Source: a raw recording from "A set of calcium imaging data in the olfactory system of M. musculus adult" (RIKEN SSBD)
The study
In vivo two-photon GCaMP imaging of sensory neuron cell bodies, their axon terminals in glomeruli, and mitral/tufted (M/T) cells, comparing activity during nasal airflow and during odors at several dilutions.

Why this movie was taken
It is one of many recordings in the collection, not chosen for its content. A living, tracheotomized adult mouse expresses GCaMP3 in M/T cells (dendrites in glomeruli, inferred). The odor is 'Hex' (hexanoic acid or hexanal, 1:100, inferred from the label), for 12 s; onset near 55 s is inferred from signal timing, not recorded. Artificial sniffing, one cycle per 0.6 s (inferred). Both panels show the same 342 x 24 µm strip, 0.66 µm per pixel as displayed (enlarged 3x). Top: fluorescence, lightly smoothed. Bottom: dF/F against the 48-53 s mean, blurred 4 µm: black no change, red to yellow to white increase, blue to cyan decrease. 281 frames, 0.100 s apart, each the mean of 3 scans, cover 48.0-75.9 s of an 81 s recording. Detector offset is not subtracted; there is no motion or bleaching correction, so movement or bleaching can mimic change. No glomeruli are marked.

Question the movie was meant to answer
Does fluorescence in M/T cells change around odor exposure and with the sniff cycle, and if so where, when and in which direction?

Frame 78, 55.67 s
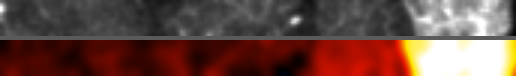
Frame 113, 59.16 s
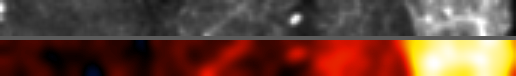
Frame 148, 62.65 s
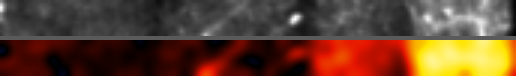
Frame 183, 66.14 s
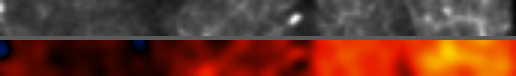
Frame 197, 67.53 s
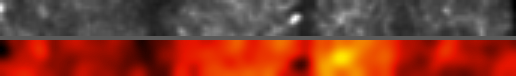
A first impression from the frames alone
The second glomerulus builds slowly through odor and holds its response more than 3 s after its neighbour shuts down. Seen: calcium joins weakly at about 55.5 s and grows to about +50% while the first glomerulus eases. It holds at +40 to 55% until about 70.4 s, although the first collapses between 66.93 and 67.93 s. It is still about +25% near 75.6 s. The same sensor dims within 1 s next door, so GCaMP3 decay alone is a poor explanation. A stepwise drop near 71 s and partial rebounds near 74.9 and 75.6 s imply continuing input or firing. Known: facilitating and prolonged glutamate signals occur in other mice [PMC8059884]. Inferred: facilitating or slow sensory input, slow odor clearance acting on a sensitive receptor, or prolonged M/T firing. According to the notes, all four recordings with this odor label show it.

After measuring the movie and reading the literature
A smell response that lingers after odor ends
In four recordings of one small brain area, presumably from one mouse, one odor-processing unit (glomerulus) stays active for seconds after its neighbour shuts off, while its sniff-by-sniff pulsing shrinks to near its pre-odor size although sniffing-linked signals continue nearby.

The tests that would settle the cause cannot be run here: there is no odor trace, no sensory-axon or glutamate recording, and no blank or other dose. What follows is firm about what is seen and not about why.

A 12 s odor drives two neighbouring glomeruli differently. The far-end one (G1) responds strongly, pulses with each sniff, adapts, and shuts off with a time constant near 0.4 s. Its neighbour (G2) starts 0.2-0.3 s later and outlasts G1 by seconds in four of four movies. In movie 17 it reads +53% in the colour panel at 67 s, +49% at 70 s and +22% at 75 s, as the first reader said. The slow build is clear in three of four, and the flat plateau ending in a step in one of four. The late 'rebounds' are no larger than noise.

Motion correction does not change the tail, and its pattern inside G2 matches the odor response. Spill from G1 fails as a cause, since G1 is below baseline by then. Sensor decay alone fails too: G2's own signal can lose 40-50% within 0.3 s. Evidence against a private property of G2 is that two other regions also rise just after offset, with a diffuse rise in gap tissue. Axial focus was not measured.

The most informative measurement is the sniff rhythm. In G2 it falls from 15-19% during odor to 5-7% in the tail, with non-overlapping intervals in four of four movies, and odor periods of similar mean activity keep 14-20%. A nearby region keeps its rhythm, so airflow continued. Single-sniff swings also shrink, although they remain 1.1-1.5 times pre-odor size. An earlier idea, that the remaining rhythm keeps an odor-like phase, did not survive: it is later than during odor in two of four, and in movie 17 the shift from baseline depends on the reference region.

I favour lingering odor or slow receptor deactivation (about 50%, inferred). G1's fast shutdown counts against it, and release from inhibition or persistent firing within the bulb remain open.

The source paper was not available. The nearest paper opened, PMC8059884, already describes slowly returning and facilitating glomerular responses and links weak inhalation coupling to possible odorant clearance; PMC13066794 describes persistent post-odor M/T activity. What is left as possibly new is narrow: within one field, presumably one mouse, and one odor label, the tail is weakly coupled to sniffing. I score it as a new case of a known kind.

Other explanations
1. Release from lateral inhibition or an OFF response when G1 stops, about 22%. For: Gm and G0 rise just after offset, and diffuse gap tissue rises too. Against: G2 was already rising during odor, and in movie 17 it remains +22% (colour) about 8 s after offset. Untested: no manipulation of G1.
2. Persistent M/T or external tufted cell activity without input, about 18%. For: tonic tail; one step-like end. Against: the step is 1 of 4; the other trials decline gradually.
3. Diffuse neuropil, glia, blood-flow or axial focus change, about 8%. For: gap tissue at columns 148-160 is +36% gray in the movie 17 tail (G2 +95%), and slow residuals of G2 and its adjacent gap correlate at 0.36-0.78, though optical spread is expected there. Against: same dF pattern as during odor, G1 moves the other way, motion correction changes nothing. Axial focus was not measured.
4. GCaMP3 decay alone, about 2%: contradicted by fast within-sniff falls in G2 itself.
Probabilities are judgement. Facilitating sensory input could explain the build-up (3 of 4) and is untested.

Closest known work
Nearest: PMC8059884 (opened, passages read), glutamate input onto M/T cells in mouse glomeruli. Same: 'prolonged increases that returned slowly to baseline after odorant offset' and slow 'facilitating' rises (hexanoic acid as example); responses differ between glomeruli for one odorant; glutamate and M/T calcium patterns correlate strongly; loss of inhalation coupling at higher concentration is linked to possible sorption or clearance. Differs: 2-8 s odors and other sensors; the passages read do not describe sniff coupling inside the post-odor tail. Left as possibly new: only that the tail is weakly sniff-coupled while sniff-linked signals persist next door.
PMC13066794 (opened, passages read): persistent post-odor M/T glomerular activity in mouse, anticorrelated with the ON pattern. Differs: G2 is active in both periods; 5 s odors, Thy1-GCaMP6f.
PMC3578271 (opened, passages read): OFF responses in juxtaglomerular neurons, not M/T tufts.
PMC4585128 (opened with offset terms, no match; only the search opening was seen): habituation of glomerular responses after 30 s odor.
PMC4219419 and PMC3610170 (not opened): M/T odor responses.

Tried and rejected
Withdrawn from my first draft: that the remaining rhythm 'stays at an odor-like phase'. On the whole G2 with bootstrap, its phase is later than during odor in 2 of 4 (16: +49 [25, 66]; 18: +63 [34, 88]) and undetermined in 17 and 20; the shift from baseline in movie 17 depends on the reference.
Rejected: GCaMP3 decay alone, in-plane motion; G1 spill-over; stopped sniffing (Gm rhythm); a smaller mean as the cause of the smaller rhythm (mean-matched windows); phase jitter as the whole cause (single-sniff peak-to-trough also drops); late 'rebounds' as renewed firing; a 3 s plateau as a general property (1 of 4).
Positive control: the 1.67 Hz measure finds 14-23% in G2 during odor against about 2-4% at other frequencies.
Raw-data handling: averaging 3 scans gives about 6 frames per sniff, which barely attenuates a 0.6 s rhythm and acts equally before and after offset; light smoothing, compression and fixed contrast are also constant in time. The excerpt ends at 75.9 s, so the end of the tail is cut off. The single plane cannot exclude axial movement. Amplitudes depend on the display black level; relative changes do not depend on it as strongly.

